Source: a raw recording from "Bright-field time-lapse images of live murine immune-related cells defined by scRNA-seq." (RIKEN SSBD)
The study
The depositors filmed single live mouse cells in bright field, then isolated each with an automated cell picker and assigned its type by single-cell RNA sequencing. One set covers three cell lines (T cell, leukemia, hematopoietic progenitor); another covers primary blood CD4+ T, CD8+ T and B cells.

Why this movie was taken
It is one of many single-cell recordings in a collection pairing live images with sequencing-defined cell types. It shows one cell of the hematopoietic progenitor line, from the three-line set, apparently imaged as a mixture (inferred from the file name). No treatment, stimulus or control is recorded; medium, temperature and substrate are unknown. Nikon Ti2-E inverted microscope, 20x objective, greyscale transmitted light, one focal plane. There is no fluorescent marker: brightness is optical contrast and depends on focus. 30 frames, 1 min apart, 0 to 29 min. The field is 32 x 32 µm, enlarged 4x to 0.08 µm per pixel, with fixed contrast and no frames dropped or averaged. The crop appears re-centred on the cell in each frame (inferred), so travel across the dish cannot be read.

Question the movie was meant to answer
What do this cell's outline, size and internal texture look like in bright field, and do they change over 29 min?

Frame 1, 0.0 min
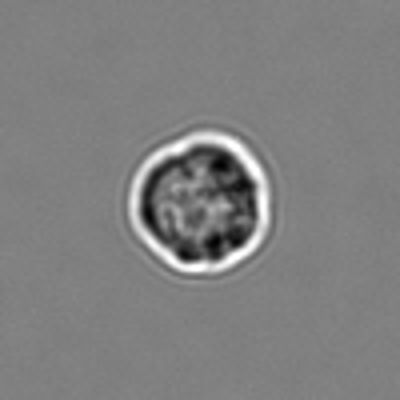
This is a single mouse hematopoietic progenitor-line cell, a dividing blood precursor that normally lives in suspension or only loosely attached. In such cells a large nucleus typically fills most of the volume, leaving a thin cytoplasm with mitochondria, vesicles and granules. A contractile actomyosin cortex under the membrane holds the cell round, and where that cortex locally weakens, contracts or polymerises actin, the surface bulges, folds or ruffles. The recording asks how stable this shape and internal organisation are over 29 min, before sequencing assigns the cell's identity.

At the start the cell is rounded and intact, about 11 µm across, with a continuous refractile margin and no long protrusion or spread lamella, so cortical tension appears to dominate over adhesion. The outline is not a perfect circle: one side bulges as a broad shallow lobe beside a slight indentation, and there is a small notch on the opposite side, probably from uneven cortical tension or low ruffles. Dense bodies gather under one flank and near the notch, while a paler, mottled region occupies the rest. That pale region is probably the nucleus and the dense bodies cytoplasmic organelles packed to one side, but without a label, and with contrast depending on focus, neither can be confirmed. Nothing here suggests division or death.

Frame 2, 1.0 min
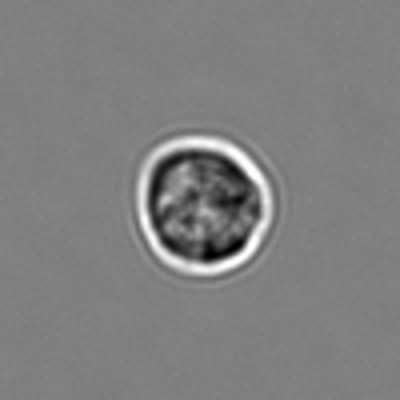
The cell is remodelling its cortex within a minute: the broad lobe and its neighbouring indentation have flattened into a smooth arc, the notch opposite has nearly gone, and a low, narrower bulge now rises on the flank where dense bodies had gathered, between a straightened shoulder and a slight concavity. Retraction of one lobe while another forms fits a shifting balance of actomyosin tension, with the cortex probably tightening in some places and yielding in others. In other cells a bleb expands in about 10–30 s and is drawn back over 1–2 min [PMC4632591], so a complete turnover between two frames is plausible. The cell may also have turned: its interior pattern matches best if rotated in-plane by about 20°. That is too little to carry the old lobe, roughly 60° away, to the site of the new bulge, so some reshaping is likely as well.

The interior has rearranged beyond such a turn. The separate dense bodies on that flank have given way to a short dense streak farther in, and a dense band lies along the formerly notched edge. Organelle movement, out-of-plane rolling or a focus change could each contribute. Overall size is nearly unchanged and the margin is continuous, so there is no sign of swelling or rupture.

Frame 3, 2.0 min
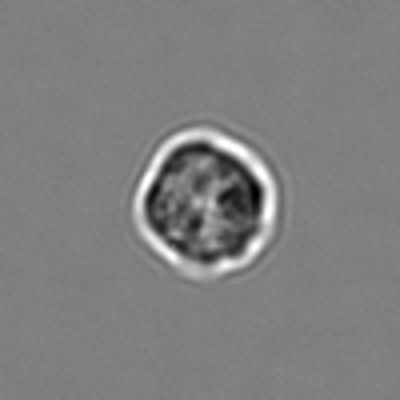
The cell is now deforming its cortex at several places at once. The single narrow bulge has merged into a broader flank, and the smooth arc opposite has become a set of shallow corners joined by flatter stretches. The margin is fainter and wider at one pole, beside a small inward fold, which probably marks a thin ruffle or low bleb pushing out. New relief all around the cell is hard to explain by rolling of a fixed shape alone, so active actomyosin remodelling becomes more likely, though rolling may still contribute.

The outline is slightly larger, about 11.5 by 12 µm. Slight flattening, membrane unfolding or a focus shift could explain this, and one frame cannot establish true swelling.

Inside, the dense streak has given way to a wider dense patch on the same flank, while the dense band at the edge has broken into smaller bodies. Organelles are probably being displaced as the cortex deforms, but one focal plane cannot separate this from focus.

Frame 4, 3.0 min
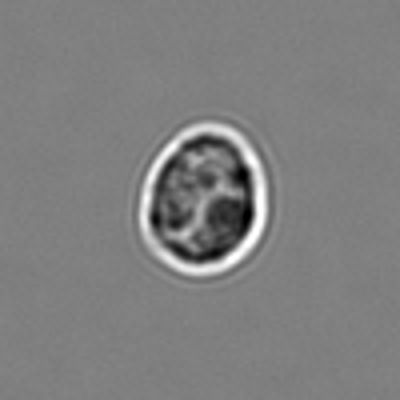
The cell has turned by about 30° in its own plane and pulled in its surface relief to become a smooth egg shape. The turn shows inside: the dense patch on one flank, a small dense spot, another dense patch on the opposite flank and the pale band between them have all moved round together. A loosely attached cell could be turned by medium flow or by its own surface movements; the frames do not tell which. The corners, the inward fold and the faint, widened margin at one pole are gone, which fits a ruffle or small bleb that lasted only a minute or so, with the cortex now probably under more even tension. The cell has narrowed to about 10 µm across while staying about 12 µm long. The larger outline at 2 min was therefore not the start of sustained swelling. Cortical contraction along one axis could produce this narrowing, but so could some out-of-plane rolling that shows a different profile.

The carried patch now appears as a rounded body about 3.5 µm wide, set off by the pale branching band. It could be a nuclear lobe, a large vacuole or clustered organelles; sharper focus may have helped reveal it. This makes the earlier reading of the whole pale region as nucleus less secure. The elongation alone is not evidence of polarised migration or division.

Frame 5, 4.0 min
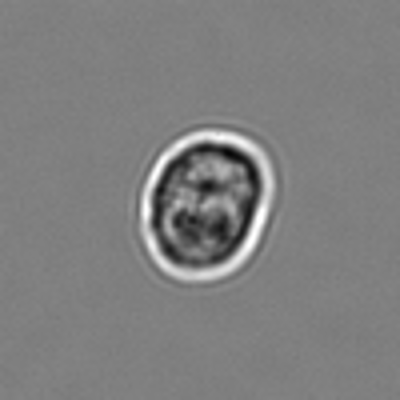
The cell keeps its elongated form while shifting where its surface bulges. It is still about 12 µm long and 10 µm wide, but its long axis has tilted, one end has broadened into a blunt shoulder, and the flank below it has straightened. Cortical tension has probably relaxed at the shoulder and tightened along that flank, although a further small turn in the same sense as a minute ago could also tilt the axis. The nearly unchanged size suggests that shape is being redistributed without a clear change in volume.

Inside, the rounded body has lost its sharp outline. Two irregular dense patches now lie side by side in that half of the cell, about 2 µm apart and capped by a pale arch. They are probably the former body and the smaller dense patch that lay across the pale band from it, brought closer together. This weakens the idea of a stable vacuole, though focus could have changed its appearance. A small dense spot nearer the middle has become darker at almost the same place. If it is the same structure, wholesale rolling is less likely. The paired patches are not evidence of separating chromosomes.

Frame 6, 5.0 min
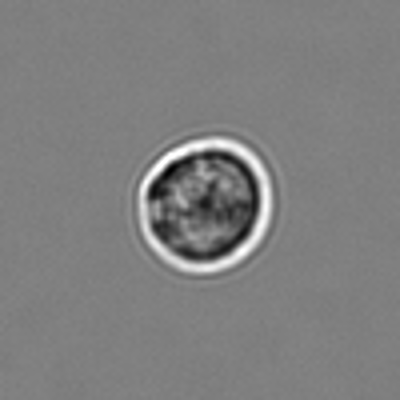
The cell has lost its elongation and rounded up: its long axis shortened from about 12 to 11 µm within a minute while its width stayed near 10.5 µm. Because the visible area shrank without a matching widening, the cell has probably either grown taller as its cortex contracted or turned so that its long axis points more toward the viewer. Real volume loss is possible, but one focal plane cannot show it. Tension is still uneven, as one side keeps a straightened edge between two blunt corners.

The two dense patches are no longer recognisable. Dense material now lies against that straightened edge in two clumps with a pale gap between them, and finer granules cross the middle. A dark spot persists but sits near the centre, about 1.5 µm from its former relative position, so my earlier use of it as evidence against rolling is weaker. Rounding this slight, with no visible chromosome plate, does not indicate mitosis.

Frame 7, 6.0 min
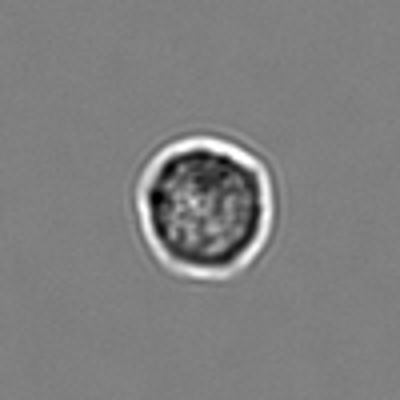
The cell has become angular again and regained the visible area it had just lost (about 7%, now about 11.5 by 11 µm). The rounding at 5 min was therefore a brief phase rather than the start of sustained contraction. A real loss and recovery of that much volume within two minutes is unlikely, so the cell probably stood taller or turned for a moment. The straightened edge seen then has curved outward, while the opposite side now carries a sharp corner between a flattened, slightly indented shoulder and a straight flank, with a second, blunter corner at the next pole. The cortex has probably tightened under the shoulder and relaxed where the old edge was. A small ruffle or fold could also make the corner, and a partial turn could have contributed.

Inside, the central dark spot and the two clumps are no longer recognisable. A compact dense body about 1 µm wide now lies against the margin, a diffuse patch sits beneath the indented shoulder, and fine granules fill the rest. The compact body could be a granule, lipid droplet or small membrane fold. With no clear nuclear boundary, organelle movement, turning and focus remain inseparable. The margin is still continuous, with no sign of rupture.

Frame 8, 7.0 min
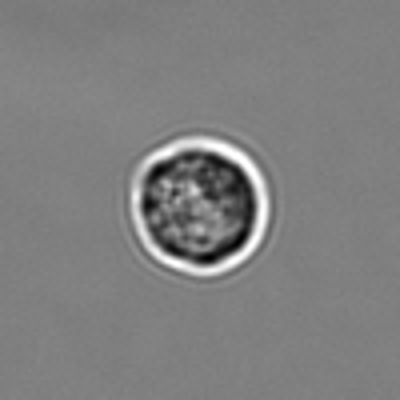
The cell has resolved one surface deformation and made another, with almost no change in size (about 11 µm across). The sharp corner and its indented shoulder have relaxed into a smooth arc, so that corner was a short-lived fold, ruffle or bulge. A shallow indentation has appeared on the previously smooth flank across the pole from it, and the lower pole now forms a blunt point between two flatter stretches. Cortical contraction has probably shifted to these new sites.

For once, some interior landmarks may carry over. A dense spot, smaller and less dark than the compact body at 6 min, still lies against the same margin, and broken dense patches remain near the former diffuse one. If they are the same structures, the cell turned little, and local cortical remodelling explains the new outline better than rolling. The fine granules have still rearranged, through organelle movement or focus, and no nuclear boundary is visible.

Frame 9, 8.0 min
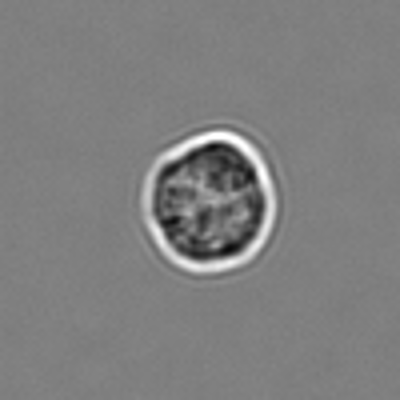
The cell is extending one deformation rather than replacing it. The shallow indentation from 7 min has widened into a long flattened flank, between a domed pole and a blunt corner. The cell is no longer than before, about 11.5 by 10.7 µm, but its long axis now points toward the dome, while the point at the opposite pole has rounded off. Sustained cortical contraction along the flank, with yielding at the dome, could produce this without a volume change. The coarse interior pattern stays within about 10° of its former orientation, including a dense region on the side of the dome away from the flattened flank, which favours reshaping over an in-plane turn of the whole cell. The margin beside the corner is fainter, as it was at one pole at 2 min, so a low ruffle or bleb may be forming there, although local tilt or focus could look the same.

Pale branching bands again separate several dense patches, recalling the pattern at 3 min. Such a recurring pattern could be a lobed nucleus or cytoplasm between organelle clusters passing in and out of focus. A dense body still touches the same side but sits about 2 µm farther along and is more elongated. If it is the same body, it moved along the edge on its own.

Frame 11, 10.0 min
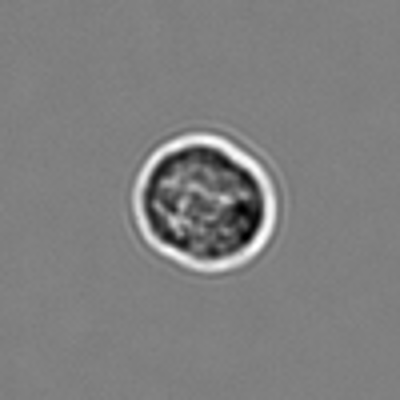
The cell first erased its earlier contraction site, then tightened at two new ones. By 9 min the long flattened flank and the fainter margin beside its corner had rounded out, so that deformation lasted only a few minutes and no bleb grew there. The cell was then nearly circular except for one small point on the opposite side. By 10 min that point has broadened into a smooth arc, and shallow indentations have appeared on two nearly opposite flanks, giving a slight waist. Local actomyosin contraction probably produced both, although a partial turn could reveal existing folds. With no visible chromosome plate or separating masses, this is not evidence of a cleavage furrow.

Dense material under the point at 9 min remains against the same side at 10 min. If it is the same organelle cluster, the cell rolled little in that minute, which favours cortical remodelling. Elsewhere, granules have rearranged around a curved pale band. The cell remains about 11–11.5 µm across, without sustained swelling or shrinkage.

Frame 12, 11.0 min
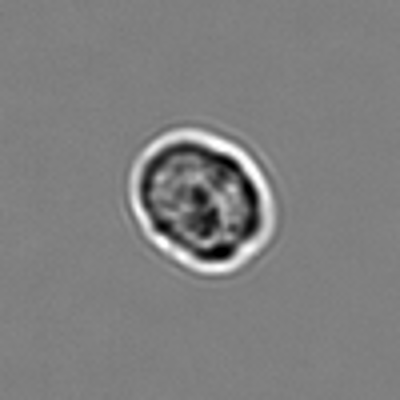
The cell has turned its slight waist into overall elongation, narrowing to about 10 µm across the two indented flanks while lengthening to about 12 µm. One indentation has flattened into a nearly straight flank and the other has become shallower. This further weakens a cleavage-furrow reading, since a furrow should deepen. Cortical contraction has probably spread along both flanks and pushed cytoplasm toward the ends, although a partial turn could also show a longer profile. The 3 min elongation was similar, so this seems to be a shape the cell can revisit.

A new shallow notch sets off a small, blunt lobe at one end, and the margin beyond the notch is fainter and wider, perhaps a low ruffle. The lobe contains a compact dense patch, probably cytoplasm or organelles pressed into it, or the optical effect of a steep edge. A dense central spot and an irregular patch have replaced the curved pale band. The dense rim has also strengthened, so a focus change probably contributes.

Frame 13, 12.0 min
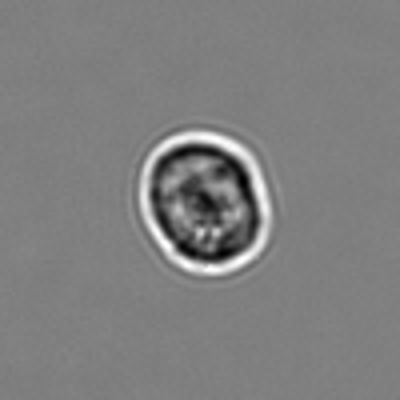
The cell has drawn in its small end lobe while staying elongated, about 12 by 10 µm, so the lobe was another brief protrusion and not the start of migration or division. The notch beside it is gone, that end is smoothly rounded, and its fainter margin has sharpened, which fits a low ruffle or bleb being retracted. The long axis has tilted by roughly 20–30°, and one flank has straightened to slightly concave, probably where cortical contraction has now shifted.

A dense central spot and a smaller one near the opposite end remain close to their earlier places. If they are the same structures, they did not turn with the long axis, so cortical reshaping explains the tilt better than in-plane rotation, though rolling out of plane is possible. The compact patch in the lobe has spread into a thinner dense rim, and two small refractile spots have replaced the irregular patch. These could be vesicles, lipid droplets or a focus effect.

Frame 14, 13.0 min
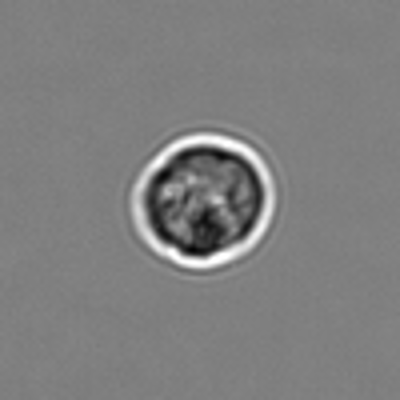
The cell has given up its elongation and reversed it: the former long axis has shortened while the direction across it widened, so the cell goes from about 12 by 10 µm to about 11.5 by 10.5 µm with its long axis now nearly perpendicular. At 5 min it shortened with little widening, whereas here the visible area is nearly unchanged, so cytoplasm has probably been redistributed as the cortex relaxed along the flanks and tightened at the ends. The straight-to-concave flank seen at 12 min now bulges outward, which supports this. A turn of the oval cell could also swap its axes, and the interior pattern cannot decide because it matches poorly at any angle.

One pole now carries a low blunt lobe between two shallow indentations, and a dense patch about 2 µm wide reaches inward from it. This recalls the dense-filled lobe at 11 min, so similar cortical yielding with organelles crowding behind it may be recurring. The margin on a neighbouring side is fainter and wider, perhaps another low ruffle or a local tilt.

The central dense spot and the paired refractile spots are no longer recognisable, so the landmark argument at 12 min against in-plane rotation gains no support here.

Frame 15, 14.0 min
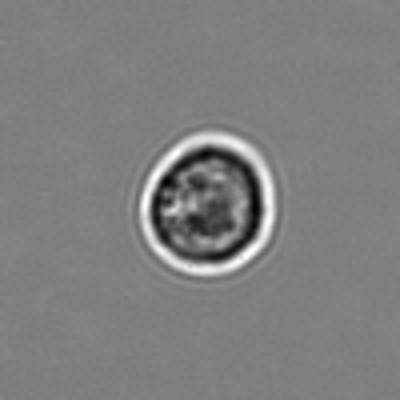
The cell has drawn in its blunt lobe and swung its slight elongation by about 45°, staying about 11.5 by 10.6 µm. With little change in visible area, the cortex has probably redistributed cytoplasm rather than changed volume. Both indentations beside the lobe are gone, and the fainter margin nearby has sharpened, so these were brief deformations too. One flank is now flatter, leading to a blunt point.

The interior pattern as a whole does not carry over from the previous minute at any modest turn, so a dense body that still lies near that flank cannot by itself exclude turning. Reshaping, a partial turn and out-of-plane rolling all remain possible.

The dense patch behind the lobe is now an irregular mass about 4 µm wide, separated from the margin by a pale band. Organelles may have drawn back as the lobe retracted, or a nuclear lobe may have come into view; the thicker dense rim suggests that focus also changed.

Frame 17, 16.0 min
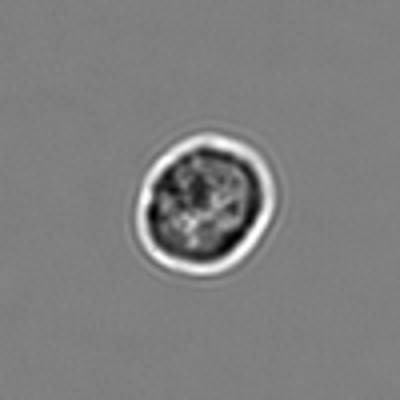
The cell pushed out and withdrew another small protrusion, then settled into a diagonal elongation. At 15 min a blunt corner stood out on one flank, where the margin was faint and the dense rim was interrupted over paler, granular cytoplasm. This fits a low bleb or ruffle, where the cortex had probably yielded. By 16 min the corner is a broad rounded end with a sharp margin, and a small notch lies just beside it, perhaps a fold left as the membrane was drawn in. Meanwhile, a flattened flank and pointed shoulder on the far side at 15 min rounded out, and the neighbouring flank straightened over a dense band. The cell is now about 12 by 10.5 µm, so contraction has probably shifted site without clear volume change, although a partial turn could contribute.

The irregular 4 µm mass gave way to two central patches at 15 min, then an elongated patch and smaller bodies. That weakens the idea of a stable nuclear lobe, though focus may hide one.

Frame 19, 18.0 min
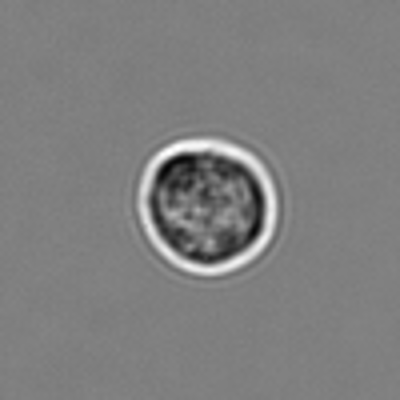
The cell squeezed out one broad lobe and took it back within about two minutes, and it turned in its own plane while doing so. At 17 min, the flank that had straightened over a dense band at 16 min had drawn in to a clear indentation and lay about 20–35° farther round. Together with a flattened flank across from it, this set off a blunt lobe, and the notch on the far side was gone. Contraction probably persisted at that flank and pushed cytoplasm into the lobe. By 18 min the indentation has filled out and the lobe is gone, so cortical tension is probably more even. The cell went from about 11.7 by 10.4 µm to 11.4 by 10.7 µm, which suggests redistribution without clear volume loss.

From 17 to 18 min the interior turned by about 30° in the same sense: the dense material along the side opposite the lobe has been carried round the edge, and the rest of the pattern fits the same rotation. A turn alone would keep the lobe, so its loss needs reshaping or some out-of-plane rolling as well. A pale area in the lobe at 17 min, perhaps organelle-poor cytoplasm or part of the nucleus, is no longer distinct, and the interior is now more finely mottled, to which focus may contribute.

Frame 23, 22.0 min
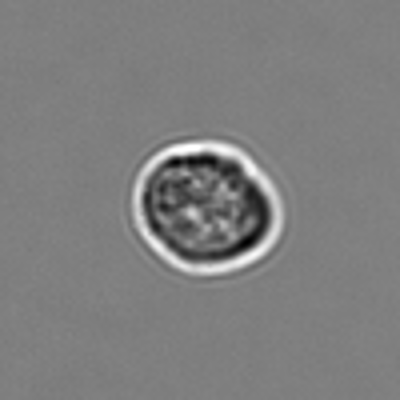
The cell left its near-round state through a run of short deformations, ending with a localised indentation. By 19 min one flank had flattened over a dense patch about 3 µm wide, and the cell had shrunk in view by about 7%, to about 10.9 by 10.5 µm. It regained that area by 20 min, at about 12 by 10.6 µm, so it had probably stood taller or turned for a moment, as at 5 min, rather than lost volume. The flank was still slightly drawn in at 20 min, when two other sides had straightened to give a rounded triangle, so contraction was probably acting at several cortical sites. By 21 min the corners had relaxed into a smooth oval. At 22 min a sharp notch has formed and sets off a broad lobe, opposite a straightened flank; the cell is now about 12 by 10.5 µm. Contraction at those opposing sites probably pushed cytoplasm into the lobe, although a turn could expose an existing fold.

The dense patch gave way to scattered bodies by 20 min, as organelles dispersed or focus changed. A smoother, paler region beside it at 19 min could have been nucleus, but it did not remain recognisable. The one-sided notch and absence of separating chromosome masses give no sign of cytokinesis.

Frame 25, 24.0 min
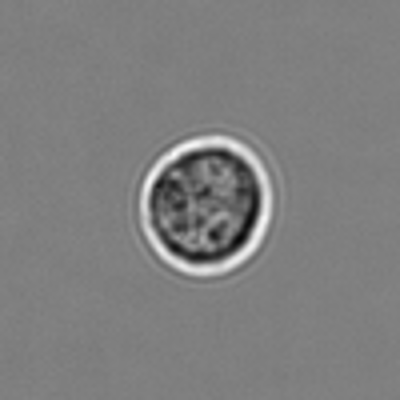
The cell has relaxed its notch and lobe and returned to a smooth oval, confirming that the notch was not a cleavage furrow. By 23 min the notch had flattened into a straight flank, and a blunt corner stood out on the far side with a thin margin over dense, curved material. Contraction had probably eased at the notch while the cortex yielded at the corner. By 24 min that corner has rounded off. The cell is now about 11.4 by 10.4 µm, slightly smaller in view, perhaps because it stands a little taller.

The interior keeps its orientation through both minutes, with the closest minute-to-minute match of the recording so far without any turn between 22 and 23 min and a fair one to 24 min. Loss of the notch and then of the corner was therefore mainly cortical reshaping rather than rolling. Between 23 and 24 min a dense body in a pale surround stays within about 0.5 µm of its place while lengthening, dense material persists on the flank that bore the corner, and a smoother region remains on the side opposite that flank. The body could be a vesicle, granule or nucleolus, and the smoother region may be nucleus.

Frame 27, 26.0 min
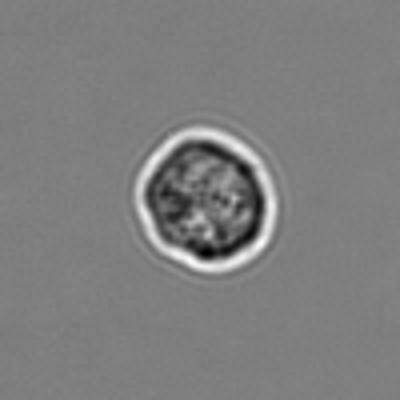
The cell has turned by about 20° within its plane and left its smooth oval, contracting its cortex at new sites. Between 24 and 25 min several interior landmarks moved round together, including the scattered dense bodies on one side, in the opposite sense to the turns at 2–3 and 16–18 min. So this cell does not spin steadily in one direction. The outline changed more than a turn can explain: by 25 min two flanks had straightened, setting off a pointed pole and, on the side holding the scattered bodies, a blunt corner with a fainter margin. By 26 min one of these flanks has domed into a rounded corner. The other has partly bulged outward, leaving a narrower indentation nearer the pole, so contraction has probably concentrated there. The very dense spot on the rim beside it could be a membrane fold or trapped organelles. The cell now measures about 11.8 by 11 µm; recovery from its smaller view at 24 min argues against lasting shrinkage.

The scattered dense bodies gathered into a patch about 2.5 µm wide by 25 min, looser but still on the same side at 26 min. The dense body in its pale surround is no longer clearly recognisable, so its identity remains open.

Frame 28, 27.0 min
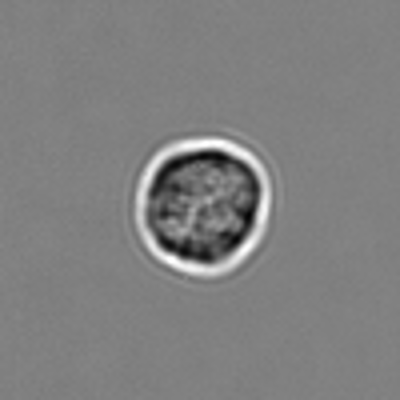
The cell has relaxed the indentation near its pole, so contraction there did not persist. That stretch now forms a shallow arc, and the straight flank across the cell from the smooth rounded side has domed outward. The formerly rounded side has itself straightened between the pole and a dense stretch of rim, so cortical tension has probably shifted there. The cell is slightly smaller in view, about 11.2 by 10.8 µm, a change within its earlier fluctuations and not evidence of volume loss.

The very dense rim spot has given way to several dense bodies spread along the same edge. Membrane may have unfolded or crowded organelles dispersed as the indentation opened, but the rim has also darkened elsewhere, so focus probably contributes. The loose organelle patch has thinned to small spots on its original side, weakly favouring reshaping over rolling. Pale branching bands again cross the interior, as at 3 and 8 min, but still reveal no clear nuclear boundary.

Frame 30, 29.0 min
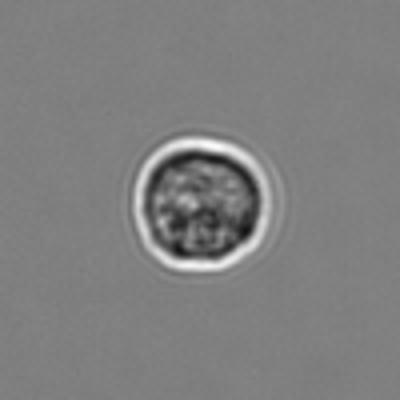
The cell ends the recording as it began, rounded and intact but still reshaping its cortex. By 28 min it had drawn in to its smallest view of the movie, about 10.8 by 10.3 µm, an area loss of about 8% that it regained by 29 min. As at 5 and 19 min, it more likely stood taller or turned briefly than lost volume. At 28 min the straightened flank had bowed out into a blunt corner, while a small notch reopened the shallow arc near the pole. The margin beyond that notch was fainter and wider, probably a low ruffle or bleb. By 29 min the notch and corner have relaxed, the pole has flattened between two blunt corners, and a shallow indentation has formed on the neighbouring flank. Contraction has probably shifted again, although a partial turn could contribute.

Coarse dense patches now crowd the half nearest the flattened pole, perhaps organelles displaced by the deformation; the thinner dense rim suggests focus also changed. No nuclear boundary is clear.

The cell is about 11 µm across, near its starting size. Over 29 min its outline and texture changed every minute or two, without sustained swelling, spreading, division or rupture, which fits a loosely attached cell with a restless cortex.

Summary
This hematopoietic progenitor-line cell stays rounded while repeatedly reshaping its surface, as expected of a loosely attached cell whose contractile actomyosin cortex works against internal pressure. Where the cortex tightens, the flank probably flattens or indents; where it yields, cytoplasm bulges outward. The cell began with a broad lobe and a small notch (0 min), which flattened within a minute. It drew into an egg shape at 3 min, rounded by 5 min, and elongated again at 11–12 min to about 12 by 10 µm, with a small end lobe that was withdrawn within a minute; by 13 min its long axis was nearly perpendicular. Another lobe appeared at 17 min and was gone by 18 min, when the cell was nearly circular. A sharp notch at 22 min relaxed by 23–24 min. The cell ended at 29 min with a flattened pole and a shallow indentation, near its starting size. It also turned in its own plane, most clearly by about 30° at 2–3 and 17–18 min and by about 20° the other way at 24–25 min. Dense bodies, probably organelles, rearranged throughout. No spreading, division or rupture was seen. Myosin and actin were not imaged, so cortical contraction is inferred, and out-of-plane rolling may contribute.

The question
The movie answers this partly. Outline and size are clear: the cell is round to oval with a continuous refractile margin, usually 10–12 µm across. Its outline changes every minute or two, as the lobed (0 min), rounded (5 min), elongated (11 min), near-circular (18 min) and flat-poled (29 min) states show. Projected area has no lasting trend, but it dips by about 7–10% at 5, 19 and 28 min and largely or fully recovers within a minute. One focal plane cannot give volume; standing taller or turning is likelier than volume loss. Texture is coarse and granular, with dense bodies, pale bands and a dense rim; its pattern carries over only partly from one minute to the next. Turning explains some of that change; how much of the rest is organelle movement is unresolved, because focus and rolling alter contrast too. The nucleus cannot be identified, and one cell cannot define its type.

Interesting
1. The cell revisits elongation (3–4, 11–12, 16–17 and 22 min) between rounder phases. This could reflect recurring cortical contraction, or an oval cell rolling. Neither alone suffices: the interior turned at 2–3, 17–18 and 24–25 min, but kept its orientation while the outline changed at 11–12 and 22–24 min. I am confident of the shape changes and fairly confident of those turns, but not of a rhythm or of what drives the turning. Fast three-dimensional imaging with myosin and membrane reporters, with and without a myosin inhibitor, would test this over a longer recording.

2. Faint or widened margins accompany some brief protrusions (2, 11 and 15 min) and sharpen as these withdraw. They may be low blebs or ruffles; confidence is low to moderate, since tilt or focus could look similar. In other cells a bleb expands in 10–30 s and retracts over 1–2 min [PMC4632591], so one frame per minute would catch only single stages. Labelled F-actin and membrane, imaged every few seconds, would help: a bleb should start without F-actin and then regain it, whereas a ruffle should contain it from the start.

3. Dense material sometimes crowds into or behind a lobe (11 and 13 min), but a lobe at 17 min held a pale area. Cytoplasmic flow may carry organelles unevenly; confidence is low. Nuclear, mitochondrial and lysosomal dyes with z-stacks could separate transport from focus and turning.

